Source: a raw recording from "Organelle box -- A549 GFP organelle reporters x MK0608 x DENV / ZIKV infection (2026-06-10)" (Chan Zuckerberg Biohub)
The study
Live A549 human lung adenocarcinoma cells carry one GFP organelle marker and one mCherry virus sensor. Wells are uninfected or given the matching virus (dengue or Zika), with MK-0608, an inhibitor of viral genome replication, or its solvent DMSO.

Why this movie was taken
It is one of 16 fields with this marker in the Zika plus MK-0608 (30 µM) arm, to compare with Zika plus DMSO and with uninfected wells. It was not chosen for what it shows; fields of a well may overlap. Top left: GFP-SEC61B (endoplasmic reticulum), maximum projection, perhaps not the full cell depth. Top right: label-free phase, one plane. Bottom left: mCherry pAL17, the Zika translocation sensor; from general knowledge, such sensors are anchored in the endoplasmic reticulum and move to the nucleus when cut by viral protease. Bottom right: merge, GFP green, mCherry magenta. Spinning-disk confocal, 0.352 µm per pixel, four frames at 0, 6, 12 and 18 h after the first; filming began a few hours after virus addition, dose not given. Cells may move, divide or detach unseen between frames. Fixed contrast, gamma 0.7, bright parts may saturate; no bleaching, drift or focus correction.

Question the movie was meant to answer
In Zika-exposed cells given MK-0608, where is the sensor signal in each cell, and do it, the endoplasmic reticulum or the cells change over 18 h?

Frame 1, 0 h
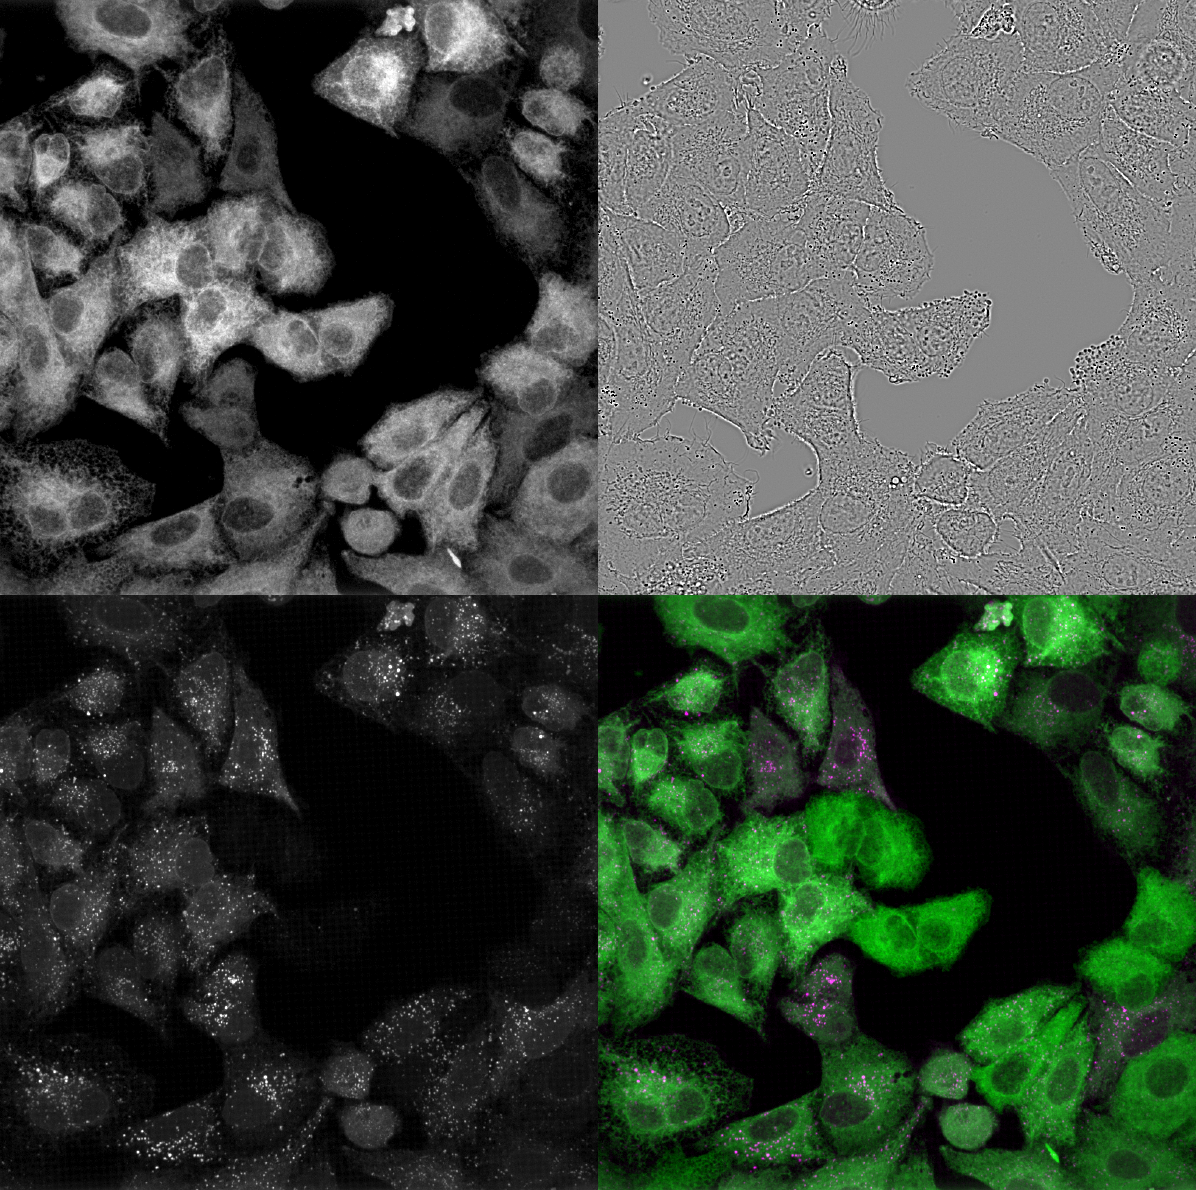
These A549 lung epithelial cells carry a reporter for an infection that MK-0608 should block. SEC61B, part of the translocon through which new proteins enter the endoplasmic reticulum (ER), marks that network and the continuous nuclear envelope. Zika normally translates its polyprotein at the ER, where the viral NS2B-NS3 protease cuts it, and remodels these membranes into replication sites. The sensor should sit on the ER until this protease frees its mCherry to enter the nucleus. MK-0608 is a nucleoside analogue that targets viral RNA synthesis, so little protease should accumulate, although incoming genomes could still be translated.

At this point most cells look uncleaved: the sensor lies in cytoplasmic puncta, often clustered beside the nucleus, over a faint haze, and no nucleus stands out clearly above its cytoplasm. Faint signal over some nuclei could be sensor above or below them. The puncta are not a simple ER pattern; they are probably mCherry collecting in lysosomes or aggregates. Expression varies: a few central SEC61B-rich cells have almost no sensor, so they cannot report infection, while some SEC61B-poor neighbours have bright puncta. The ER is reticular in flat cells, with intact nuclear rims. Cells border open substrate, and two rounded ones may be dividing or loosely attached. This frame cannot tell which cells took up virus.

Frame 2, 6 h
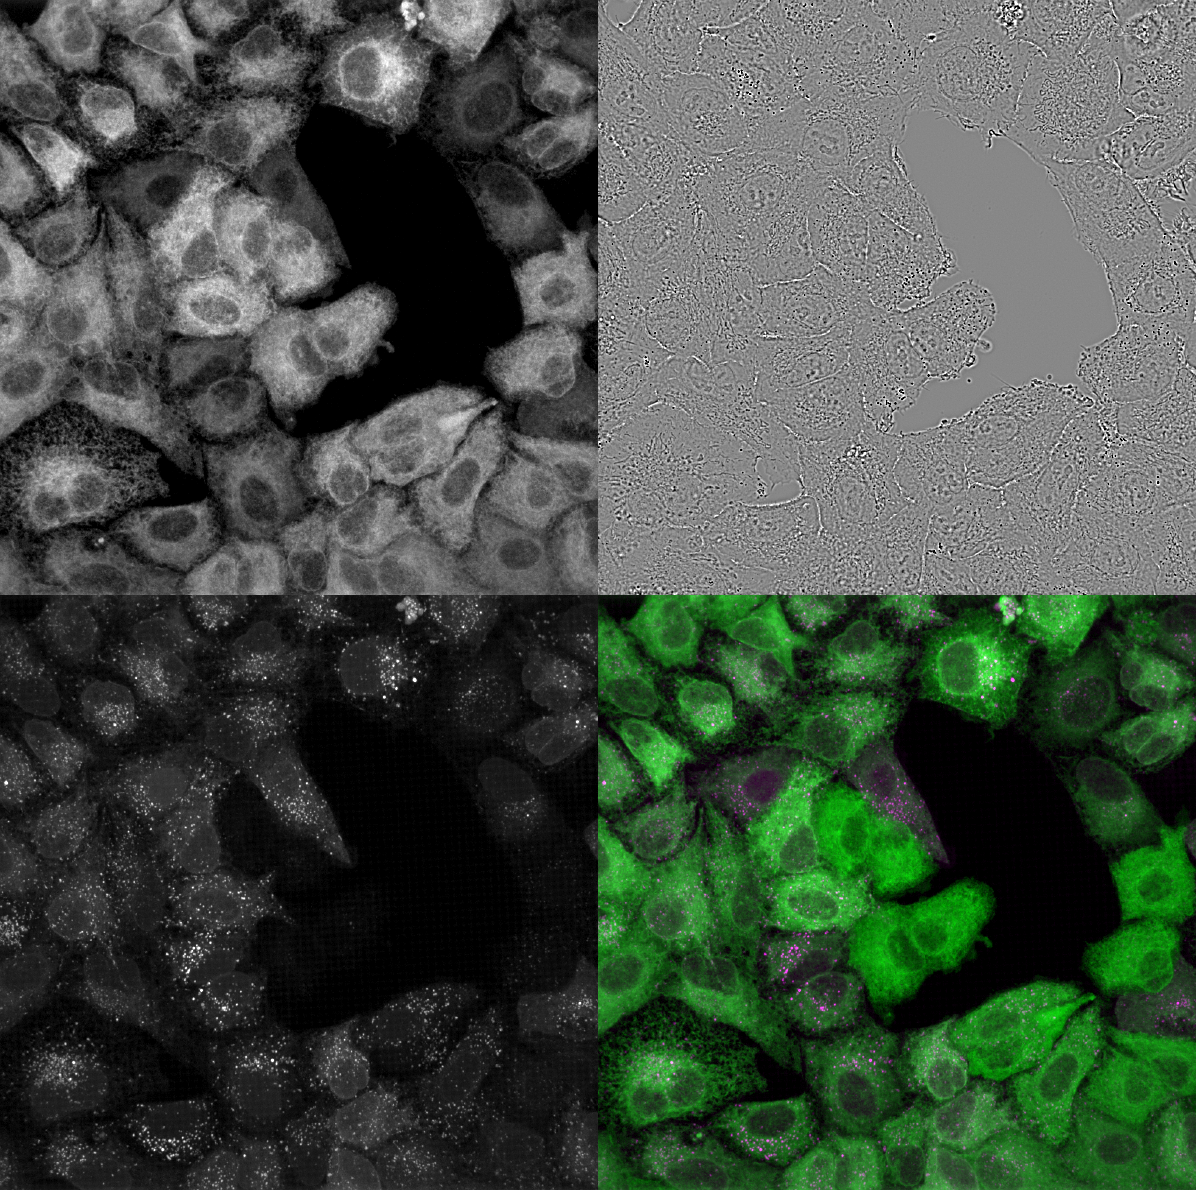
The epithelium is closing its gaps: cells at the free edges have spread and migrated, shrinking the large patch of bare substrate and nearly filling the smaller one. The two rounded cells are gone from their old position, where flatter cells now lie. They probably spread, perhaps after dividing, but the 6 h interval hides which. Such motility suggests that the cells remain healthy, with no visible cytopathic effect.

Most sensor remains as cytoplasmic puncta, consistent with little viral protease. One SEC61B-poor cell left of the sensor-negative group now has diffuse mCherry over its nucleus at about cytoplasmic level. This could be slight cleavage from incoming-genome translation, but also freed mCherry from host proteolysis, or sensor above the nucleus made obvious by weak SEC61B. It is not clear translocation. The sensor-negative cells remain uninformative. The ER keeps its network and smooth nuclear rims, without obvious dense perinuclear clumps that would suggest viral remodelling.

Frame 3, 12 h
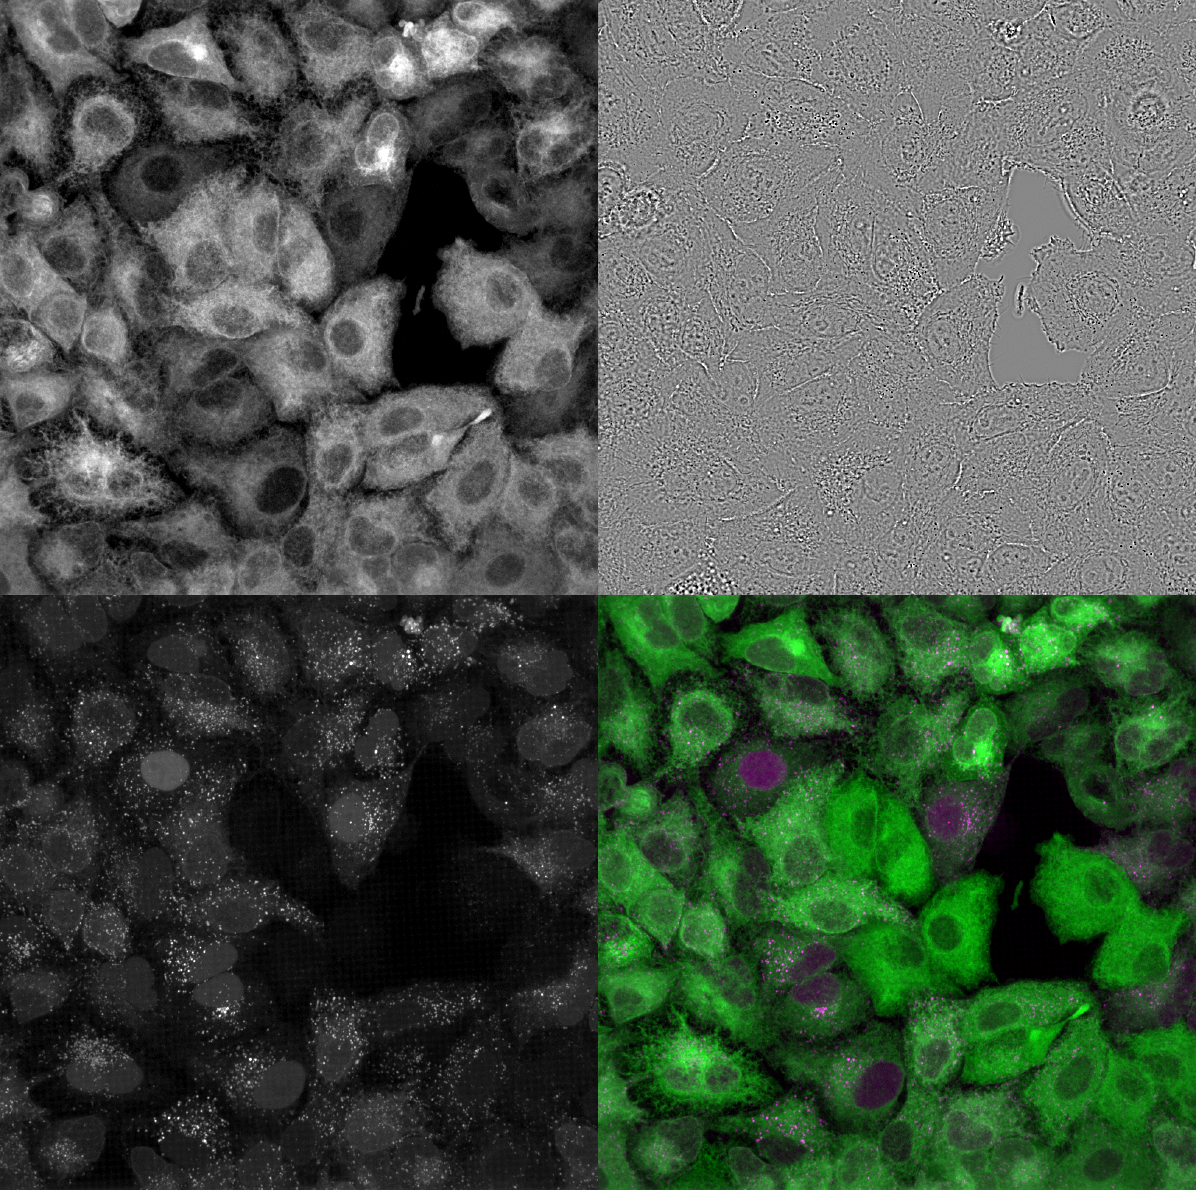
Freed mCherry is now entering nuclei in a minority of cells. In the SEC61B-poor cell flagged at 6 h, nuclear signal has about doubled and stands several-fold above its cytoplasm, so this is translocation rather than sensor lying above the nucleus. A SEC61B-poor cell at the gap edge, two adjacent nuclei below the sensor-negative group and a cell further down show weaker filling, while keeping their puncta. Many other nuclei carry only the faint signal also seen in uninfected wells.

Uninfected fields at this time, with or without MK-0608, show no comparably filled nuclei, so general host cleavage is unlikely and Zika protease is the better explanation. A Zika field given only DMSO already has many strongly filled nuclei, so MK-0608 is probably holding the infection back. This could be protease made from incoming genomes or slowed replication. Weak SEC61B preceded the clearest case, so it need not be an effect of infection.

The ER stays reticular with clear nuclear rims in most cells. The large binucleate cell at lower left has drawn its ER into a denser, spiky mass, while a cell above the gap and a few near the upper edge have compact juxtanuclear ER patches. Nuclear mCherry is also rising, weakly, in the binucleate cell and the one above the gap. The brightest responder has no patch. Continued gap closure argues against widespread cell damage.

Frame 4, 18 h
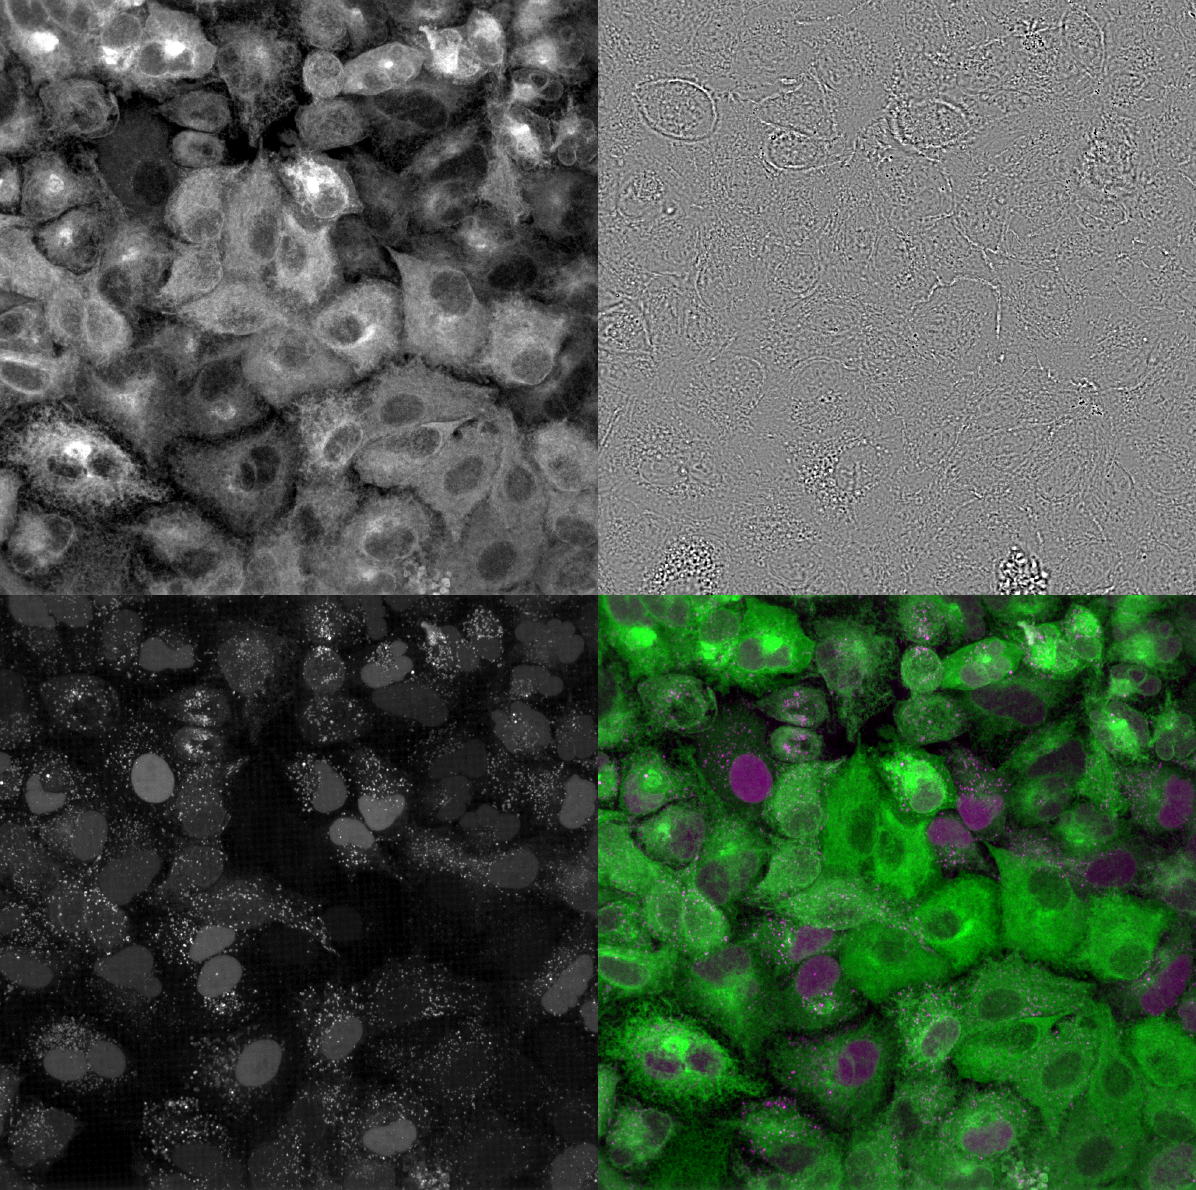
Freed mCherry is accumulating in many more nuclei, and ER reorganization is spreading. The brightest responder fills further, the pair below the sensor-negative group has brightened, and two filled nuclei now lie at the former gap edge, perhaps after division. The binucleate lower-left cell has nearly doubled its nuclear mCherry again while its ER has gathered into a bright patch between and above the nuclei, so the two changes advance together there.

Many cells, mainly upper and left, now gather SEC61B into dense juxtanuclear patches, some beside indented nuclei. Zika is known to concentrate ER beside the nucleus at replication sites (PMC10754076). Uninfected fields, also crowded and with or without MK-0608, develop neither such spreading patches nor filled nuclei, which argues against crowding, the drug or routine host cleavage. Infection is therefore probably progressing despite MK-0608. It lags, because the DMSO-treated Zika field already had at least this much nuclear filling about 6 h earlier and by now has more, with rounded cells and debris. The brightest responder still lacks a patch, so filling does not require one. A sensor-negative cell has formed a perinuclear crescent, a shape that marks viral RNA in Zika-infected cells (PMC7708840); it may be infected without being able to report it. Cut mCherry can build up under steady protease activity, so its level is not a measure of replication.

The epithelium has closed the large gap. A blebbing cell or cell remnant lies at the lower edge, but there is no widespread cell loss.

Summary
In these A549 cells, SEC61B marks the ER, where Zika would make its polyprotein and protease; that protease should free mCherry from the sensor to enter the nucleus. MK-0608 should limit viral RNA synthesis, though incoming genomes may still be translated. At 0 h, sensor lay mainly in cytoplasmic puncta, and the ER was reticular. By 6 h, cells had spread into bare substrate, and one SEC61B-poor cell had diffuse mCherry over its nucleus. By 12 h, that nucleus was clearly filled and several others weakly so; a binucleate cell had condensed, spiky ER, and a few others held bright ER patches. By 18 h, many nuclei held mCherry at varied levels, and ER patches were common in upper and left cells. The large gap had closed, without widespread cell loss. Uninfected fields show neither nuclear filling nor spreading ER patches, and a Zika field with DMSO shows both earlier and more strongly. The sequence therefore fits Zika infection that MK-0608 delays but does not fully block.

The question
Largely answered. Sensor was mainly in cytoplasmic puncta at 0 and 6 h, clearly entered a minority of nuclei at 12 h, and filled many by 18 h while puncta persisted. Sensor-poor cells cannot be scored. The ER changed from mostly reticular (0 and 6 h) to condensed in a few cells (12 h) and in many (18 h), while others stayed reticular. Cells spread and became crowded, without obvious mass death. A strict count of strongly filled nuclei rose from about 2 at 12 h to about 16 at 18 h here, and from 2 to 17 in another field of this well. One DMSO-treated Zika field had 23 and 34 at those times; three uninfected fields had at most 5 and 2, mostly bright cells rather than true filling. The lag behind DMSO is thus roughly 6 h. It rests on few fields and one well per arm, starting cell density differed, and six-hour gaps limit timing and make some identities uncertain.

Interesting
1. MK-0608 seems to delay infection rather than stop it: filling and ER patches appear in two fields of this well at 12 to 18 h, later than with DMSO. The compound is a chain-synthesis inhibitor with EC50 values of about 5 to 15 µM against related flaviviruses, and similar for Zika, in other cells (PMC4862633), so partial escape at 30 µM is plausible. Moderately sure of the delay, unsure of the cause; measure viral RNA and NS3 with dose and time of addition. Some patches sit in nuclear notches, but uninfected nuclei can also be lobed, so notching alone is weak evidence.

2. The earliest strong responder was SEC61B-poor, and its nucleus filled without a visible ER patch, whereas in the binucleate cell ER condensation and weaker filling advanced together from 12 h. Cleavage may be detectable before ER reorganization, or sensor dose may set when filling is seen. Few cells support this; track many at shorter intervals, normalizing to total mCherry.

3. Puncta persist in cells with filled nuclei (12 and 18 h) and are just as common in uninfected cells, so they are a property of the sensor line and not a sign of infection. They may be lysosomal mCherry or aggregates the protease cannot reach, or newly made sensor. Confident of persistence, not identity; test with a lysosome dye, an uncleavable sensor and a protease inhibitor.

